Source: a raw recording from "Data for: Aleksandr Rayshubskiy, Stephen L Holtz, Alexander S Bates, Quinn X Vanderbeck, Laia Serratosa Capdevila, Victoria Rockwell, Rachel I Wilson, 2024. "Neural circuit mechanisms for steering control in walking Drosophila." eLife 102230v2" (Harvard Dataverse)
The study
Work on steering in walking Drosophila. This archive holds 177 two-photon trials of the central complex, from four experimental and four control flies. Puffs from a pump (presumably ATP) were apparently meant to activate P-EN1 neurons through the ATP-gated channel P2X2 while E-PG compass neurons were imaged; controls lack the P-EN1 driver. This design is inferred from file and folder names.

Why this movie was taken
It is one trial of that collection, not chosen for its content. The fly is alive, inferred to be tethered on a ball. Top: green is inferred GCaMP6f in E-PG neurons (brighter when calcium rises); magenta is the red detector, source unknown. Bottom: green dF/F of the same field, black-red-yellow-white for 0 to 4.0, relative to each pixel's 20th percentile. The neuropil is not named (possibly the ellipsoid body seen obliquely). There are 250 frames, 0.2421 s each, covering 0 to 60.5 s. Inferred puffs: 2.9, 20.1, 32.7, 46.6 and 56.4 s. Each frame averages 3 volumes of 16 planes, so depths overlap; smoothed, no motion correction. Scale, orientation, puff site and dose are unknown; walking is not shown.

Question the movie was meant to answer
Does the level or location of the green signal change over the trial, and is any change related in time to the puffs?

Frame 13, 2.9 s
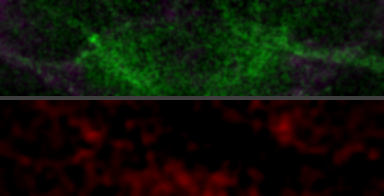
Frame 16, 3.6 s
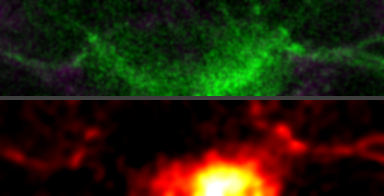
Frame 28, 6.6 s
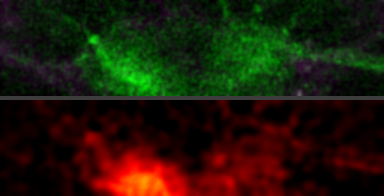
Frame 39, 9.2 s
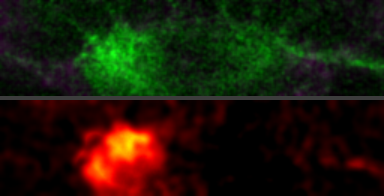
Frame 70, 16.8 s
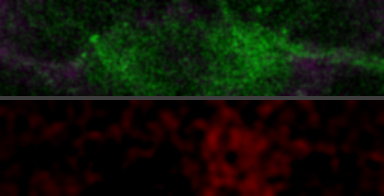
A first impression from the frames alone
Each puff imposes nearly the same bump position, whatever state the ring was in. Seen: within about 0.5 s of each inferred puff, E-PG dF/F surges low in the same flank (3.4-3.6, 20.4-20.7, 33.0, 47.1, 56.9 s). The ring beforehand had no clear bump (first, third), a bump in the opposite flank (second, fourth) or a bump moving over the crest (fifth). Established: P-EN1s project to the ellipsoid body with an offset and normally rotate the bump relative to where it is. Inference: a modest push through P-EN1s should give an endpoint that depends on the starting position. A fixed endpoint instead suggests strong drive from a fixed subset of P-EN1s that resets the compass to an absolute position, overriding the attractor.

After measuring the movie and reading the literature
Every puff sends the fly's compass home
In one fly, all 14 chemical puffs meant to excite turning-signal neurons left the brain's compass activity in nearly the same part of its ring, an effect the authors themselves noticed and used.

Some tests could not be run: P-EN1 activity was not imaged, the pipette was not moved, and walking is not shown. The cause therefore rests on two controls and on the paper. One test came out mixed: the old bump did not fade after every puff.

The compass of a walking fly is a patch, or bump, of activity in a ring of E-PG neurons, which P-EN1 neurons push round as the fly turns. The first reader noticed that every puff seemed to put the bump in the same place.

That is correct here. Five of five puffs left the bump at 299-310 degrees (spread 4), and none of 5000 sets of random times was as tight. The flank there never exceeded 0.74 dF/F outside puff windows, against 4.29 within them. Across three trials of this fly, 14 of 14 puffs ended at 265-316 degrees, 13 within 20 degrees of the mean.

Whether the starting position mattered is harder to judge, because only seven of the 14 puffs met a clear bump. All seven ended at 299-316 degrees, from starts between 46 and 312, with no dependence on start (p = 0.80). Five of those shifts were alike, +84 to +133 degrees; the other two, -8 and -93, are what argue against a fixed rotation. A second fly had one endpoint in four of four puffs, but its starts were all alike. Two puffed controls without the driver showed no significant surge.

Old-flank activity fell in six of ten fly 17 puffs that moved the bump far (five of six with a clear starting bump), and in four of four in fly 23. Full replacement through inhibition is likely but untested.

Averaging depths, smoothing and the cut-off lower edge make the angles approximate, and shifting the analysis moved them by up to 13 degrees. They would not lock a several-fold surge to the puffs. Movement was about three pixels or less.

The authors knew. Their Methods put the pipette in the protocerebral bridge near glomerulus 4 and say "the bump tended to jump to the same location in every trial"; they timed puffs by hand to get large jumps. The starts were therefore not random. The captions describe relative bump change and both jump directions, not absolute end against start. The ids I tried for the earlier Green papers could not be opened.

The observation stands, and so does the core of the interpretation, a fixed endpoint set by local drive. It is a known property of the method, reported in the source.

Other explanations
1. Fixed rotation from the starting position. Against: 2 of 7 clear-start puffs (shifts -8 and -93 deg) do not fit the +84 to +133 of the others, and end does not depend on start. For: those five shifts are similar, and fly 23 cannot exclude it. Likelihood 0.04.
2. Constancy from puffs timed at similar starts. The Methods say puffs were hand-timed to maximise the jump, and many starts lie near 190-225 deg. Against: clear starts at 46, 171, 177 and 312 deg reach the same endpoint. Narrows the test. Likelihood 0.05.
3. Movement, pressure or image processing. Against: displacement of about 3 px or less, several-fold rise in one flank, no significant surge in 2 controls. Averaging depths, smoothing and cropping blur the position but would not time-lock it to puffs. Depth motion not excluded. Likelihood 0.02.
4. ATP acting without P-EN1, or a turn triggered by the puff. Against: 0 of 2 controls show it. Walking is not visible. Likelihood 0.03.
5. Evoked patch added to a surviving old bump. Partly true for about 0.25 s (frame 85). The old flank did not fall in 4 of 10 far-moved fly 17 puffs, but fell in 5 of 6 with a clear starting bump and 4 of 4 in fly 23. Likelihood as the full account 0.2.

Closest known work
Nearest: PMC12279373 (opened; the source): same flies, same effect, stated in Methods. Left as new: only a before-after regression, not in the passages I read.
Green et al. 2019, cited there for the method and for bump jumps: PMC7688015, the id I tried, is not in the open collection, so not checked. PMC6320684, the id I tried for Green et al. 2017, also not available; I recall P-EN stimulation at one bridge glomerulus there, an untested lead.
PMC5440168 (opened, passages): P-EN activation excites E-PG neurons ex vivo; no local resetting in the passages seen.
PMC5306390 (opened, passages): model in which the bump jumps to the place of focal input to E-PGs; different input cell.
PMC5529380 (opened, passages): model in which input to one side of the bridge rotates the bump; the fixed-direction alternative.
PMC10881397 (opened, passages): ATP/P2X2 in the bridge, but by iontophoresis onto PFL2 output neurons; no compass reset in the passages seen.
PMC10881393 (opened, passages): nothing relevant found.

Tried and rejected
Random-time draws for endpoint concentration and time-shift nulls for flank rise. Ring-centre shifts and raw-change phase. In-plane registration, duplicates, saturation. Clear-start subset and old-flank fading: these led me to drop a general claim that the old bump is replaced, and to drop a -30 deg shift (fly 17 trial 5, 21.8 s) that became -8 with a shorter window. An earlier '4-8 times stronger' is withdrawn as a general figure: the ratio of new to old peak is 3.9-21 in fly 17 (the largest where the old bump was nearly absent) and 1.8-4.2 in fly 23. Control fly 04 could not be unwrapped, so region means were used after a failed first run. Two no-puff trials not opened (limit of five).

